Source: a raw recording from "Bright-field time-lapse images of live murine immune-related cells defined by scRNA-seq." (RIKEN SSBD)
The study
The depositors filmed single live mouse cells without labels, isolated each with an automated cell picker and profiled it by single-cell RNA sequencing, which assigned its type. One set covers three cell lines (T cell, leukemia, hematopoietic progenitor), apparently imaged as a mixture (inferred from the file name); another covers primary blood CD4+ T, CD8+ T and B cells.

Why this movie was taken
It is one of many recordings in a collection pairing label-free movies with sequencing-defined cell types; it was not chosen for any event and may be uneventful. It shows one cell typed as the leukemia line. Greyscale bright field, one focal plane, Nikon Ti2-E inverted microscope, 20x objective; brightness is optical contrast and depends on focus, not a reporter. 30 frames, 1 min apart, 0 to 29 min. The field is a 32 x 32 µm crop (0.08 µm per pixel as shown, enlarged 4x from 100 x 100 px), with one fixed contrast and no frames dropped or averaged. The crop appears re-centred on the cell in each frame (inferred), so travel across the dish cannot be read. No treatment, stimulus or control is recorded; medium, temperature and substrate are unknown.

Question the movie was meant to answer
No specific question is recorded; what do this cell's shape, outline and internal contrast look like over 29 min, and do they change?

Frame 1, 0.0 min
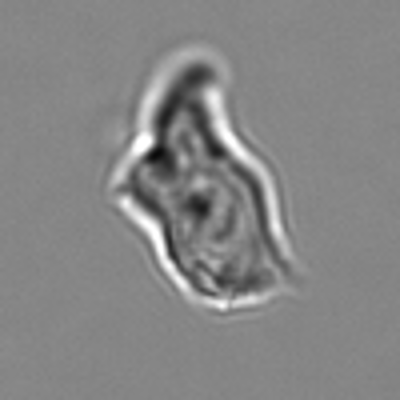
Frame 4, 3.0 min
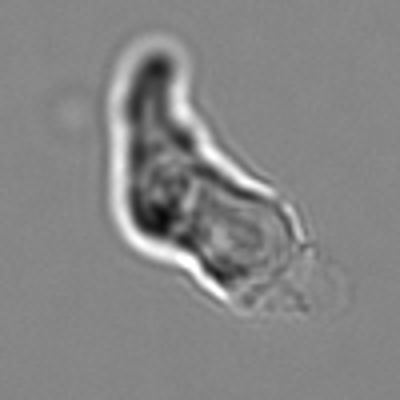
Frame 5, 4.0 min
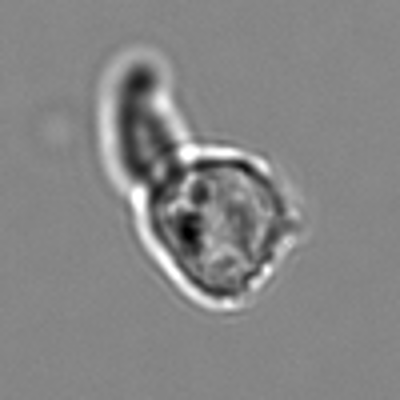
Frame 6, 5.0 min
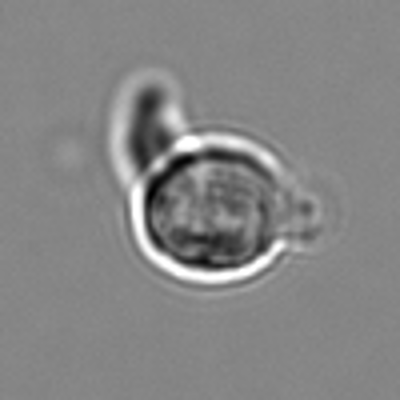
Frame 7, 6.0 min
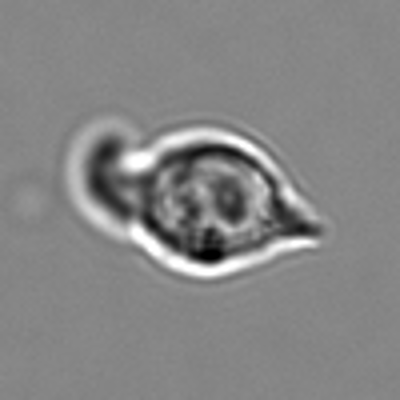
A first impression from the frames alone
The spot that supported tail anchoring fails to return where a fixed tail predicts it. Seen: at 0-7 min the faint spot keeps a near-constant offset of roughly 7-8 µm from the tail tip, by eye. Applying the same offset later puts it inside the crop at about 15, 16, 18, 28 and 29 min, yet no spot is evident there. Inference: the tail moved relative to the spot, or the spot drifted, lost contrast or detached. The earlier conclusion that anchoring cannot be tested after 7 min is therefore too weak: the simple picture of one tail fixed beside one fixed spot for 29 min is probably wrong somewhere. The spot could also have been linked to the tail rather than fixed to the dish, which would undermine the early anchoring evidence too.

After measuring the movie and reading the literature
Parked tail lets go and leaves spot behind
In this one cell the debris spot does not come back because the tail, parked beside it for seven minutes, jumped away and left the spot outside the picture; a faint dark line from the tail then often points roughly back to the parking place, but whether it is a thread that holds the cell is untested.

First, what could not be tested. There are no uncropped frames or stage records, so the background pattern used below cannot be proved to belong to the dish. Whether any thread holds the cell is untested. All counts concern one cell unless stated.

The reader noticed that a faint spot 7-8 µm from this leukemia cell's tail is missing later, where a fixed tail would predict it. That is correct: in 5 of 5 named frames a template finds only 4-7% of its normal amplitude.

The crop follows the cell, but its movement can be recovered. The grey background carries a faint pattern shared between frames. With cell and spot masked, 216 frame pairs agree to a quarter of a native pixel, and rotated frames give weaker peaks. As an independent check, the masked spot then stays in one place to about 0.1 µm.

In these coordinates the tail tip is still to 0.3 µm for 8 of 8 frames while the body travels 14 µm. It then jumps 6.8 and 8.7 µm and leaves with the cell. The spot's position lies outside the crop in 22 of 22 later frames. Early parking was therefore real, the spot was not attached to the tail, and the tail was not fixed for 29 minutes. The apparent vanishing is an effect of the moving crop following a tail that let go. A stage shift is the remaining loophole; the spot's failure to stay beside the tail argues against it, unless the spot is camera dust.

A faint dark line also leaves the tail tip. It points within 11° of the abandoned site in 14 of 15 scorable frames, and within 12° in 15 of all 22 later frames. It could be a retraction fibre or tether. Much goes against a strong claim. The scorable rule favours the old site; the local tail axis explains 8 of the 14 rays; the best meeting point lies 1.6 µm from the old site, outside the bootstrap spread; separate time windows disagree. The tip's retreat at 18-24 min accompanies a downward move of the whole cell, so it shows no pull.

Another leukemia cell, plate2_3, has a visible trailing line in 30 of 30 frames and a tail that pauses and jumps, but its line follows the cell axis and its anchor is poorly located. By eye, two further leukemia movies did not show such a line.

Among papers opened, PMC3808352 is nearest: an anchored, elongating neutrophil rear under perturbation. What remains new is a measured park-and-jump in an unperturbed leukemia-line cell and a possible thread. Parked and jumping uropods are a known kind of behaviour, and the record reports neither.

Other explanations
1. Spot linked to the tail (about 2%): it stays fixed while the tip wanders, is left behind at 7-8 min, and is absent at 5 of 5 tail-linked positions checked.
2. Spot floated off, faded or defocused, as the cause of its absence (about 2%): amplitude is steady to its last visible frame and its place is then off-frame. Its later fate is unknown.
3. Stage or field shift with the tail still fixed to the dish (about 6%): registration alone cannot exclude this if the pattern belongs to the camera. Against: a dish spot would have stayed beside the tail. Weaker support: ray bearings swing between about 122° and 224°; the T cell on plate 2 stays within about 3 µm, but that is another plate. For it: plate2_3 also jumps at 7-8 min; no shared cause was found, but none was excluded. If the spot were camera dust, the main argument would fail.
4. The ray is the tail tip's diffraction ring or the local tail direction (about 35%). For: the local tail axis fits 8 of 14 rays within 12° (median 11°), against 14 of 14 for the old site, which was also part of the scorable rule. Against: at 16, 19 and 23 min the ray is 29-40° off the local axis and 1-9° off the old site; the streak is visible at 17-22 min.
5. Thread real but ending elsewhere: not excluded; errors are systematic (+3 to +10° at 8-16 and 26-29 min, -1 to -9° at 18-23 min).

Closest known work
Nearest opened: PMC3808352 (passages read). Neutrophils lacking filamin A fail to retract the uropod; it cites myosin-light-chain-kinase-inhibited neutrophils whose thin rear stays anchored and elongates as the cell advances. Same: anchored thin rear. Differs: perturbed neutrophils in chemotaxis. Left as new: only a quantified park-and-jump of the tail in an unperturbed leukemia-line cell, with a possible thread toward the old site.
PMC9763939 (passages read): human B-cell leukemia and lymphoma lines under agarose; ROCK inhibition gives elongated adherent cells; two lines oscillate around one spot through protrusive activity. Same: leukemic cells with uropods. Differs: confined, and no thread proposed.
PMC8230032 (passages read): about 20 µm neutrophil membrane tethers under flow. Differs: rolling under shear.
PMC9786993, PMC11473597 (abstracts only): long thin retraction fibres left by migrating cells.

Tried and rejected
Gain alone saturated the frames. The first ray search, without flank or halo correction, picked up the spot's dark ring in frames 3-7, and at 14 min gave 114° where the corrected search gave 176°; many of its later rays were weak. Anchor maps lacked values at the old site in three of five windows; in the 17-24 and 25-29 min windows the old site ranked only within the best 12.8%. The ray test's scorable rule used the old-site direction, which favours it; no tailless cell was run as a negative control. plate2_3, where the line is visible by eye, serves as positive control (30 of 30), but its rays nearly follow the cell axis and its best anchor (3, 30) µm is loosely bounded (x -17 to 7, y 26 to 49), so it does not test a fixed anchor. Its last step is a 19.6 µm return whose registration peak barely beats the second one (16.2 against 15.1), so that step is not relied on. Registration of plate11_57 and plate8_25 was disconnected and not redone.
PROCESSING: the movie is a moving crop enlarged 4x. The moving crop does produce the apparent vanishing of the spot. Frames were averaged back to 100 x 100 px before measurement; no projection, frame averaging or frame loss is recorded. Background subtraction in a check could distort a faint line, but the streak at 17-22 min is also seen without it.

